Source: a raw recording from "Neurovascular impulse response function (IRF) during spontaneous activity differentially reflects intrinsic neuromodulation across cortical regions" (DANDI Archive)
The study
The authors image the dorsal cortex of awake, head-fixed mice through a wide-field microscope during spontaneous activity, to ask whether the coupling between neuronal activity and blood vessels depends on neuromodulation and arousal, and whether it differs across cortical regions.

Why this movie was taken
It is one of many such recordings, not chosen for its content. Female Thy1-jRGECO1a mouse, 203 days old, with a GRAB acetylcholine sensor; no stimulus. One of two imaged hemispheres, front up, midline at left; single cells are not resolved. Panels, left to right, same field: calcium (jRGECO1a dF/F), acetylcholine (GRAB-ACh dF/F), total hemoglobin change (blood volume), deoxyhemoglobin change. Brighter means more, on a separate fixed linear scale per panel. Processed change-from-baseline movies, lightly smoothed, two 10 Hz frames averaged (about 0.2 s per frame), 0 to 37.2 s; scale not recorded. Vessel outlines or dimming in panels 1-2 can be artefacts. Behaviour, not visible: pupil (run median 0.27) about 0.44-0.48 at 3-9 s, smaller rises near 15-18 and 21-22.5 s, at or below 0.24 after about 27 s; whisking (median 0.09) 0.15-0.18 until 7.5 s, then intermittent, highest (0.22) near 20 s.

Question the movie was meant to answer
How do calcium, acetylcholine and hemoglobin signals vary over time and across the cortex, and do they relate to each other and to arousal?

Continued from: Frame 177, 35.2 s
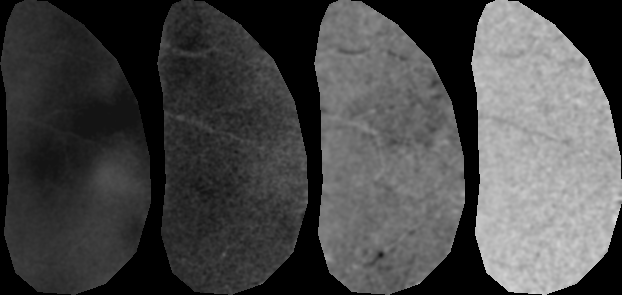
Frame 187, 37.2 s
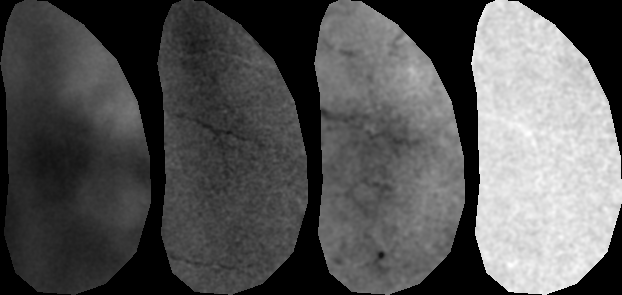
The low-arousal cortex probably extracts oxygen faster than blood replaces it, until anterolateral firing is followed by new inflow. Pyramidal populations fall broadly quiet by 35.6 s, then fire strongly in anterolateral cortex from 36.0 s, joined by lateral cortex at 36.2-36.6 s. Anterolateral firing lapses at 36.8-37.0 s and returns by 37.2 s, while the medial focus stays silent.

Acetylcholine sinks deepest in frontal anteromedial cortex, to the floor of the display at 36.2-36.6 s, then partly recovers, first along medial and posterior cortex. Because deoxyhemoglobin is then at its peak, reduced absorption is an unlikely cause, so a weak cholinergic rise is probable.

Deoxyhemoglobin climbs across tissue from 35.6 s as blood volume falls, and the presumed vein turns from low to high by 36.6 s, so the earlier oxygenated inflow was brief. The vein's acetylcholine imprint darkens although its volume is low, which ties that imprint to oxygenation rather than filling.

By 37.0-37.2 s anterolateral blood volume rises, about a second after firing began there, as deoxyhemoglobin eases. Local coupling thus again appears with acetylcholine low, while widespread cholinergic surges mainly accompany medial recruitment.

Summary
Cholinergic axons, pyramidal populations and blood vessels move this cortex between two recurring states. In the aroused state, acetylcholine rises cortex-wide, most anteromedially, while pyramidal cells fire in a medial focus. This lasted longest from about 1 to 7 s, with the large pupil and whisking. Shorter episodes came near 14-15.4, 16.6, 19.4-21.5, 23.4-25, 31.2 and 33.8 s; the last two occurred with a small pupil. In the quiet state (about 9-13, 18-19 and much of 26-37 s), acetylcholine is low, especially anteromedially, while lateral, anterolateral and frontal populations switch on and off within tenths of a second. Blood follows more slowly. Volume over the medial focus rose after firing and outlasted it, peaking near 7.4, 15.6, 20.6 and 25.0 s. A branching vessel, probably a pial arteriole, filled first and a neighbouring curved vein later. Deoxyhemoglobin fell in tissue and then in presumed veins, and climbed again as the extra blood left. Smaller anterolateral, lateral or frontal inflows followed firing near 11-13.5, 29-31, 34.4 and 37 s.

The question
The movie answers this partly. Calcium is patchy and fast, acetylcholine is broad with an anteromedial bias, and hemoglobin is delayed and smoother. In 1.5 s averages acetylcholine follows whisking (r about 0.8) and pupil (0.7, or 0.9 with the pupil 1.5 s later), as cholinergic axons do in other work (PMC10238096); 31.2 s shows a surge with a small pupil, as whisking rises again. Blood volume follows local calcium by about 1 s across the imaged cortex, and still does so in the low-acetylcholine stretch after 25 s, so high acetylcholine is not required. Coupling looks uneven but not absent anywhere: it is strongest medially and anteriorly and weakest posterolaterally, and the brief medial bursts at 16.6 and 31.2 s brought little clear local inflow. One animal, few events and no noradrenaline measurement prevent a causal test of neuromodulation. The vein's acetylcholine imprint mirrors its deoxyhemoglobin, so slow acetylcholine changes may be contaminated; the abrupt surges at 16.6 and 19.4 s came with little hemoglobin change and are safer.

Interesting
1. Anteromedial acetylcholine swings most, from lowest (19.2 s) to highest (19.4 s), and usually holds its excess last. This could mean denser cholinergic input or slower clearance. Anteromedial cortex also swung strongly in recordings from two other mice, but in this mouse's other hemisphere medial cortex as a whole did, so confidence is moderate; a ligand-insensitive GRAB mutant and imaging of cholinergic axons would test it.

2. Lateral firing collapses as the medial focus activates, within 0.2 s (19.4, 31.2, 33.8 s), while midline-directed vessels abruptly lose blood volume. In other mice, brief whisking comes with subtle whole-body twitches (PMC13326863); such a movement could recruit trunk or limb cortex and shift venous pressure. The repetition is clear, the cause a guess; body video, muscle recording, somatosensory mapping and two-photon vessel diameters would separate movement, pressure and artefact.

3. Deoxyhemoglobin rises well above its baseline whenever arousal lapses (10.4-11.2, 19.0, 23.6 s) and highest in the late quiet state (26.6-27.4, 33.4, 36.8 s), each time with the presumed mid-cortical vein above tissue. Flow may fall before oxygen use does. Confidence is moderate to low; laser-speckle flow, oxygen measurements and vessel identification by angiography would test it.

